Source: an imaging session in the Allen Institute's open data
# A still picture persists in mouse visual cortex as the cells that carry it change

Visual neurons are often described as reporters of change, which fire when a picture appears and fall quiet if it stays. In this mouse's primary visual cortex, the average of nearly 2,900 neurons seemed to do just that. It jumped when a pattern of stripes rotated and was back at its old level within about a second.

That old level was not silence. Each pattern had its own group of cells that stayed active for as long as the pattern remained, even beyond 20 seconds. Many of these cells took seconds to turn on, taking over as earlier responders faded, yet turned off in a fifth of a second. When the mouse rested, the whole depth of imaged cortex broke into bouts of a 3.6 Hz rhythm, which weakened the held picture without erasing it. Meanwhile the mouse, at an early stage of training, showed little sign of using any of this information.

All measurements below come from one hour in one animal. Results from other work and guesses about mechanism are marked as such.

## The circuit and the experiment

Primary visual cortex receives the eye's signals through the thalamus, mainly in layer 4. That layer feeds layers 2 and 3 above it, and layer 5 below sends output to other parts of the brain. Many of the neurons prefer edges of one orientation. Some, classically called simple cells, also care which side of the edge is bright.

The mouse was a three-month-old male whose neurons, excitatory and inhibitory alike, were targeted with the calcium indicator jGCaMP8s. The indicator was tethered to ribosomes, which confines it largely to cell bodies (Grødem et al., 2023, Nature Communications). A two-photon microscope followed 2,894 cells in eight planes, each 400 µm across, at recorded depths of 46 to 324 µm, about 9.5 times a second. Activity is given as the percentage rise in a cell's fluorescence over baseline (% ΔF/F).

Cell bodies were smallest at 244 µm and clearly larger at 324 µm. The lower planes may therefore span layer 4 and the top of layer 5, although that is shallower than usual and no histology confirms it.

The task was the first stage of change-detection training in which the mouse must earn its water (Groblewski et al., 2020, Frontiers in Behavioral Neuroscience). A motionless black-and-white grating fills the screen. Now and then it rotates by 90°, and a lick within a second earns a drop. Licking too early postpones the change. There were 332 changes, with no blank between gratings. A grating typically stayed for 9 seconds, and the longest for 50. The mouse was free to run on a disc, and "movement" below means running or licking.

Four gratings were used: 0°, 90°, 180° and 270°. The published protocol centres a black–white edge on the screen, so gratings 180° apart should have the same stripes with black and white exchanged. I call each the other's negative.

## 1. Four groups of cells hold four pictures

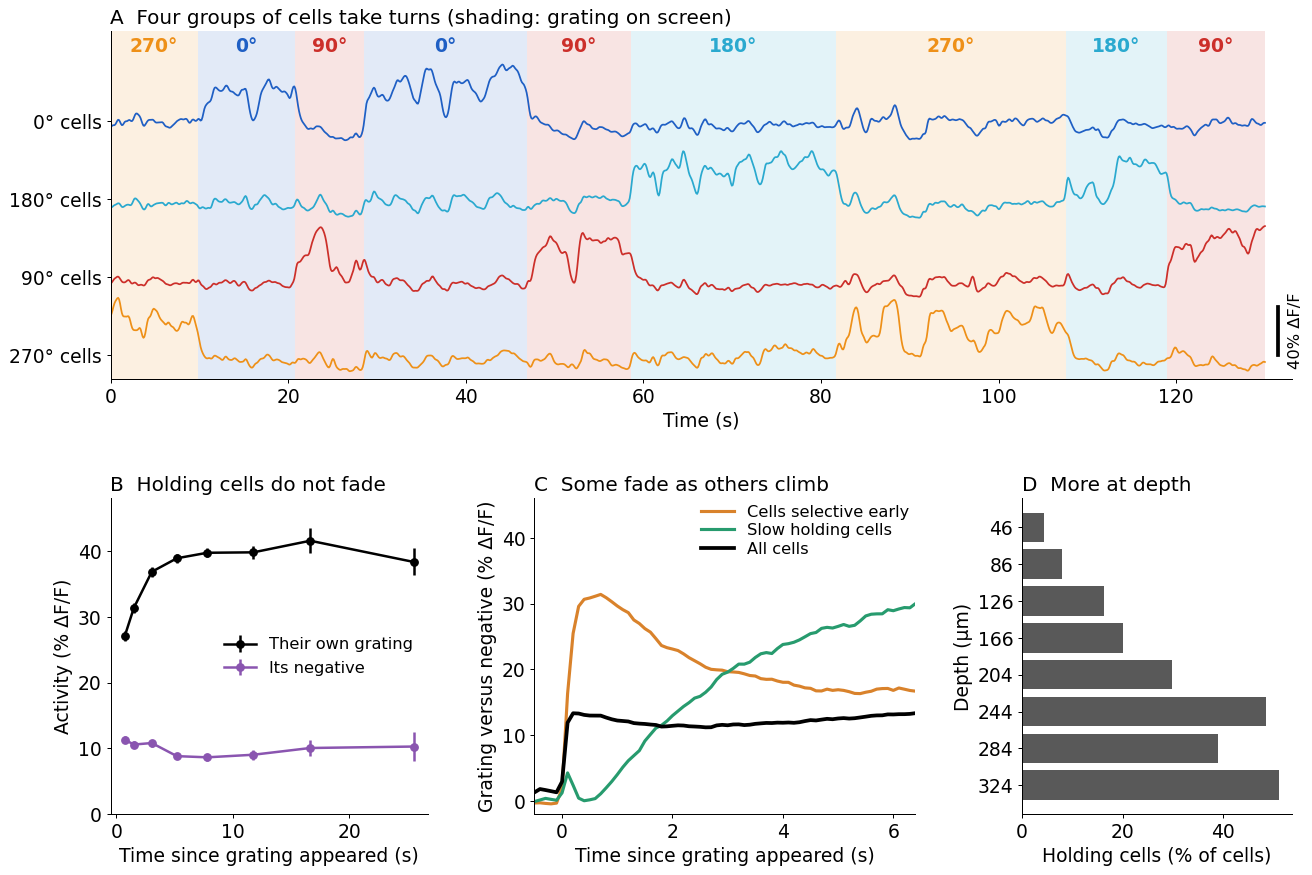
*A: mean activity of each group over about two minutes. B: holding cells in the moving mouse, with standard errors. C: the difference between a grating and its negative on held-out trials; for all cells, its root-mean-square size. D: share of holding cells at each depth.*

Four to six seconds after a change, the activity of 89% of cells still depended on which grating was present. In many the dependence was slight. In 871 cells, or 30%, it was strong: the grating explained more than 15% of their trial-to-trial variation, and the best and worst gratings differed by more than 10% ΔF/F. No cell met this standard when the grating labels were shuffled. I call these holding cells.

They formed four groups of 178 to 283 cells, one for each grating. On trials not used to choose them, they averaged 27% ΔF/F for their own grating, 6% for its negative and 4% for the perpendicular gratings. The negative was thus nearly as ineffective as stripes at right angles. Only 13% of holding cells responded even half as well to it. The groups were largely intermingled, and 89% of their members had the same preference in both halves of the hour.

The held signal did not fade. While the mouse was moving, holding cells stood at about 40% ΔF/F after 5 seconds and nearly the same beyond 20 seconds, though only 11 presentations contribute to that last value. From 3 seconds onward, a third of a second of population activity identified the grating 97% of the time on held-out trials, against 25% by chance.

Holding cells are defined by their late activity, however, and other cells did fade. About 380 cells met the same standard between half a second and a second after a change. The lead of their own grating over its negative shrank from 31% to 17% ΔF/F within five seconds, while slower cells climbed to replace them. Across all cells, the difference between a grating and its negative therefore stayed nearly level: 13% ΔF/F at 0.2 seconds, 11% at 2–3 seconds and 13% at 6. In estimated spiking it opened about four times higher before settling to a plateau.

Holding cells made up 8% of the cells at 86 µm and 39–51% of those in the three deepest planes. Signals were generally larger at depth, and without the size requirement the contrast shrank to 26% against 39–54%. Stray light from surrounding tissue does not explain the tuning, since 99% of holding cells kept their preference when that light was subtracted in full.

Holding cells behave like simple cells that are fed a lasting signal about where light and dark lie. Sustained input from the thalamus is a likely source. Small eye movements could keep refreshing that input, and eye position was not available. The groups did persist when the mouse neither ran nor licked.

## 2. Many cells turn on ten times more slowly than they turn off

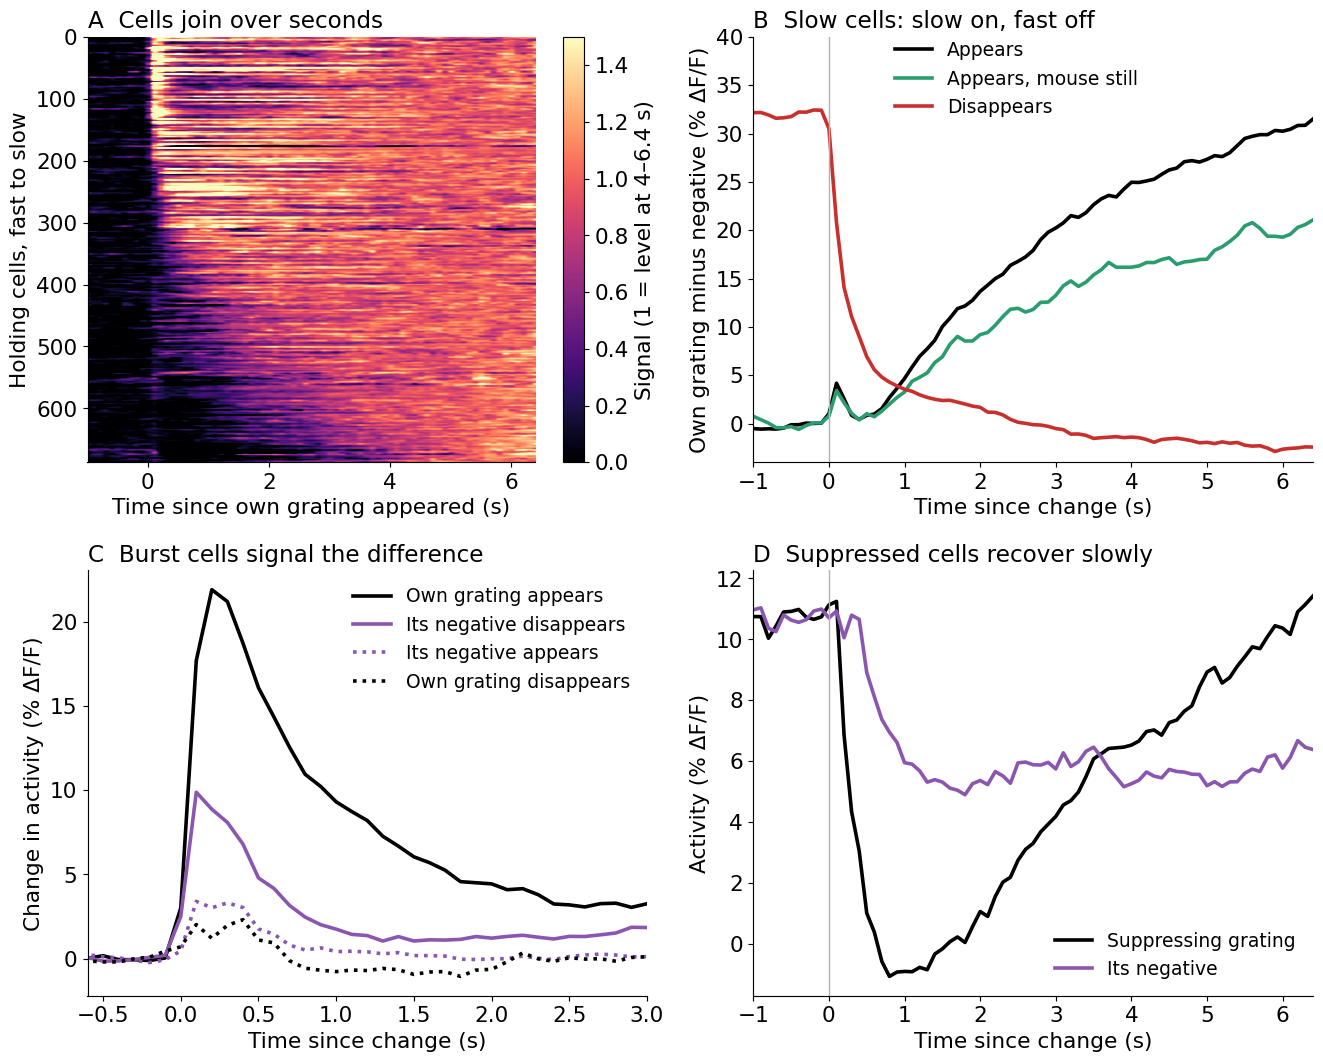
*A: holding cells ordered by speed. B: slow cells when their grating appears or disappears. C: cells with a brief response. D: suppressed cells. In each panel, cells were ordered or classed on half the trials and are shown on the other half.*

The holding groups took time to assemble. Among the 689 holding cells that clearly told their grating from its negative, 45% reached half their eventual signal within 0.3 seconds. Another 36% needed more than a second, and half of those needed more than two. Speed was a stable trait of a cell, with a rank correlation of 0.72 between separate sets of trials. Slow cells were about equally common among holding cells at all depths from 86 µm down.

The slow cells gave a small blip at the change, lapsed for half a second, and then climbed. They reached half strength at 2.1 seconds and were still rising at 6. When their grating disappeared, they lost half their signal in 0.2 seconds.

A sluggish indicator would slow the fall as well as the rise, so it cannot easily explain this asymmetry. It may exaggerate it, because estimated spiking reached half strength sooner, at 1.2 seconds. Reward and running do not explain it either. The climb took 2.0 seconds on the 112 unrewarded trials in which the mouse stayed still.

Other work has found that some cells in layers 2 and 3 grow more responsive over 10 seconds of a drifting grating while others weaken, and has traced this to particular inhibitory circuits (Heintz et al., 2022, Nature Communications). Here a similar split appears with a motionless picture, and the growth extends to the deepest plane. My guess is that each slow cell receives steady excitation together with inhibition that wears off over seconds. Removing the picture would remove the excitation at once, which would account for the fast fall.

## 3. The opening burst carries a reversed trace of the old picture

Within 0.4 seconds of a change, 61% of cells increased their activity for at least one grating, and 31% did so by more than 10% ΔF/F. This burst drew on a partly different set of cells from the held picture. Only about half of the holding cells were among the strong early responders.

The pattern of cells that separated a grating from its negative in the burst correlated only 0.44 with the late pattern, after allowing for noise. By 2–3 seconds the correlation had reached 0.87. Even the early overlap was enough for one readout to serve throughout. Trained on the rise in activity during the burst, it identified the grating 97% of the time then, and about 90% of the time 6–10 seconds later.

The burst also depended on what had just left the screen. Roughly 200 to 270 cells preferred one grating to its negative at first and kept little of that preference later. They rose by 20% ΔF/F when their grating appeared. They also rose by 9% when its negative disappeared, against only 2% when their own grating disappeared. About 78% of them showed this ordering.

This is what a cell should do if it responds partly to local changes in brightness. Removing a black stripe brightens a patch of screen much as adding a white stripe does. The probable source is rebound in the light- and dark-sensitive pathways that begin in the retina. The burst thus mainly describes the new picture, mixed in these cells with a reversed trace of the old one at less than half the strength.

## 4. Some deep cells are suppressed first and recover over seconds

In 6% of cells, a particular grating drove activity below both its earlier level and the level it would later reach. No cells did this at randomly chosen times. The dip was found in 1% of cells at 86 µm and in 16% at 324 µm.

On held-out trials, these cells fell from 11% ΔF/F under the previous grating to about zero within a second, then needed some five more seconds to recover. The suppressing grating's negative took them only to a steady 6%, so losing the previous picture may explain about half of the fall. On average, and in about half of the individual cells, preference reversed over time: the grating that suppressed them most at one second drove them more than its negative at five. The dip was also present in the still mouse, though recovery was less complete.

The recovery resembles the climb of the slow cells. Both could reflect the same waning, picture-specific inhibition, visible as a dip only in cells that were already active. This remains a guess, since inhibitory cells could not be identified.

Few cells ignored the screen entirely. Just 132, under 5%, showed neither an early response nor a lasting preference, a share that rose to 10% when light from surrounding tissue was subtracted in full. Even these 132 were not idle: 45% changed their activity with movement, and 73% followed the rhythm described next. With only two orientations on offer, they may simply have preferred something that was never shown.

## 5. At rest, the cortex beats at 3.6 Hz

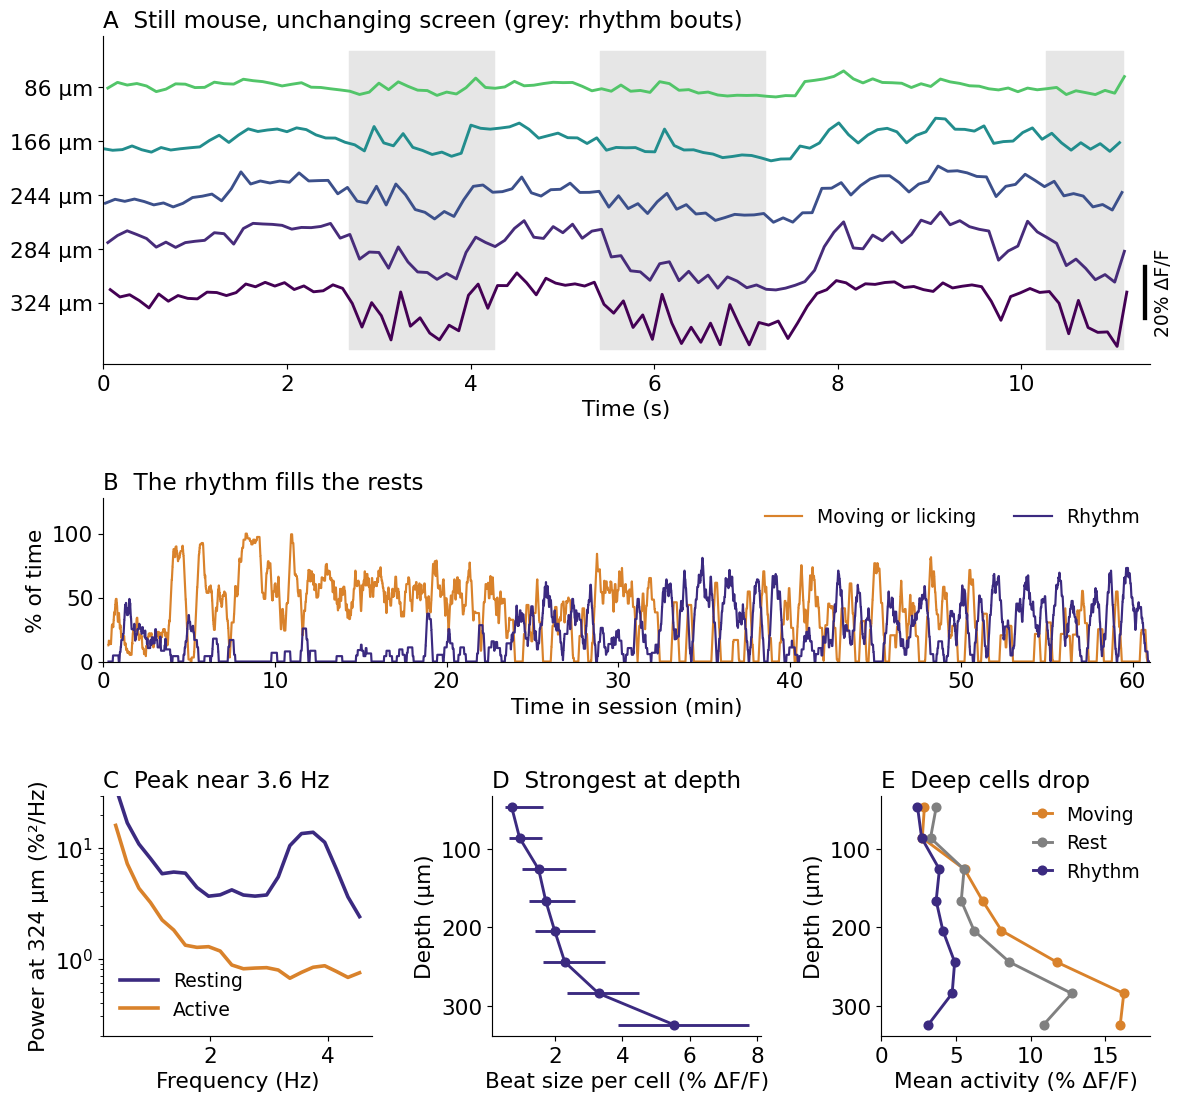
*A: mean activity at five depths. B: movement and rhythm across the hour. C: strength of fluctuations at each frequency. D: median and middle half of cells. E: mean activity by state, where "rest" excludes rhythm bouts.*

After about 23 minutes, the mouse began to take long rests. At rest, meaning more than 10 seconds without running or licking, the cortex alternated between steady activity and rhythmic bouts. In the deepest plane, power near 3.6 Hz was 16 times greater at rest than in the active mouse.

The hour held 427 bouts, typically lasting 1.5 seconds and at most 9. They occupied about half of all resting time, or 30–60% depending on how strictly a bout is defined. They crept in as stillness lengthened, filling 13% of the first two seconds after a movement, 30% of the time at 6–10 seconds, and 52% at 20–30 seconds.

Nearly every cell carried the beat, and 85% still did so after full subtraction of the surrounding tissue's light. All eight planes beat within about 16 milliseconds of one another. The beat in a typical cell was six times larger at 324 µm than at 86 µm.

Deep cells were much less active overall during bouts. Mean activity at 324 µm fell from 11% ΔF/F between bouts to 3% within them, while at 86 µm it barely changed. The rhythm therefore looks like repeated silencing of normally busy cells, broken by brief shared volleys.

Brain motion from breathing is an unlikely cause. Motion should brighten some cells and dim others, yet fewer than 1% beat in opposition. Holding cells also beat more strongly when their own grating was present.

Electrical recordings have described a 3–6 Hz rhythm in the visual cortex of awake, immobile mice. It has been proposed as a counterpart of the primate alpha rhythm, arising in the loop between thalamus and cortex when arousal signals weaken (Senzai et al., 2019, Neuron). That is probably the rhythm seen here. Familiar pictures can also trigger a similar oscillation (Gao et al., 2021, Journal of Neuroscience). In this resting mouse, a new picture promoted bouts only after a delay. They were hardly more common in the first second, but then doubled, from 32% of the time just before a change to 64% some three to four seconds after it.

## 6. The mouse's state scales the picture without erasing it

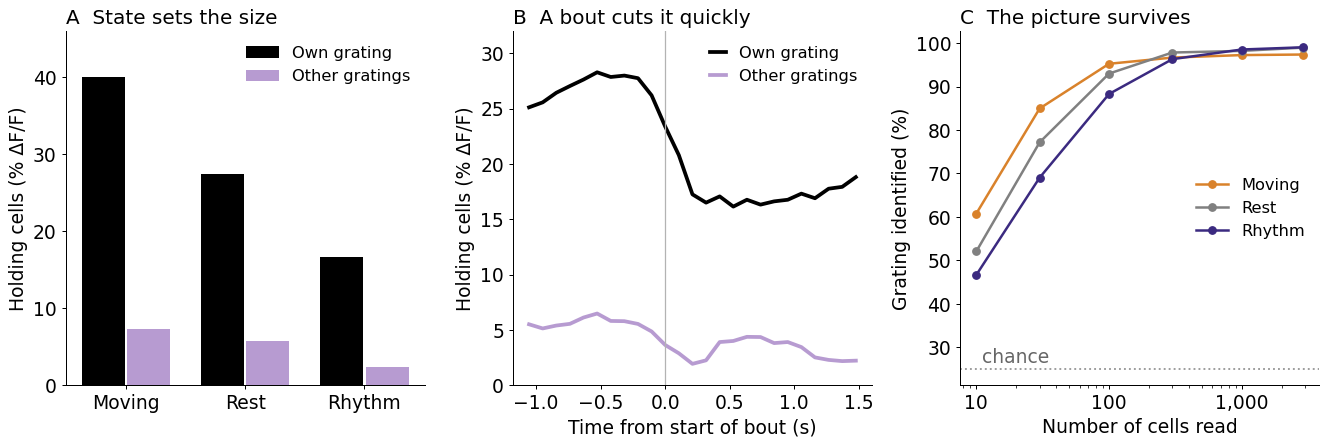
*A: holding cells in three states, at least 3 seconds after a change. B: their activity as a bout begins. C: how well randomly chosen cells identify the grating on held-out trials.*

With their own grating on screen, holding cells averaged 40% ΔF/F during movement, 27% at rest between bouts, and 17% during bouts. Rest came mostly late in the hour, but slow drift cannot explain these levels, which were much the same in the second half alone. Within a single presentation, the grating signal was weaker inside bouts than outside them in 86 of 89 cases.

Movement did not lift all depths alike. At 324 µm it raised activity in about 40% of cells and lowered it in 5%. At 86 µm the balance reversed, with 7% raised and 39% lowered, though typically by less than 2% ΔF/F.

Rest also made cells fluctuate together. With the grating unchanged, pairs within the active group had a mean correlation of 0.06 during movement and 0.15 at rest. Pairs drawn from that group and the group for its negative went from zero to 0.08. A shared influence at rest thus reaches even cells with opposite preferences.

The rhythm cost information in small sets of cells. Thirty random cells identified the grating 85% of the time during movement and 69% during bouts. With 300 cells the gap had gone, and the whole population scored 97–99% in every state.

The remaining errors all confused a grating with its negative. Those during movement came from about 15 presentations in the first ten minutes, mostly of the 0° and 180° pair, and after that the moving mouse's cortex was read almost perfectly. Early shifts of gaze could have done this by sliding the stripes across the retina, but that is untested.

Oscillations of this kind have been reported to reduce visual responses (Einstein et al., 2017, Journal of Neuroscience). Here the opening burst was 1.3 times its session average in the moving mouse and 0.8 times at rest, whether or not a bout was under way. Bouts cut the held signal but, over the 40 or so changes that fell within them, took nothing measurable from the response to a new picture. A thalamus that switches from steady relay to burst firing might behave this way.

## 7. The cortex registered changes that the mouse did not report

The mouse licked in time after only 39 of 306 changes, or 13%; the other 26 changes came with free water. It also licked after 9 of 35 sham changes, or 26%, when nothing happened on screen. Its own licking habits would have produced about 30 successes by luck, give or take 5. Evidence that it detected changes is therefore weak at best. Once the long rests began, it succeeded on only 11 of 206 changes.

The visual cortex was not the obvious limit. Within half a second, its activity identified the new grating 97% of the time on missed changes, as on successful ones. Bursts were somewhat larger before successes, but the difference vanished among trials in which the mouse had recently moved: 1.12 times the average for successes and 1.13 for misses.

What this animal probably lacked was the link from a visual change to a lick, or the motivation to use it. The held pictures, the slow climb and the bursts were thus present without good task performance. One session cannot tell whether earlier exposure to these gratings had shaped them, or whether further training would.

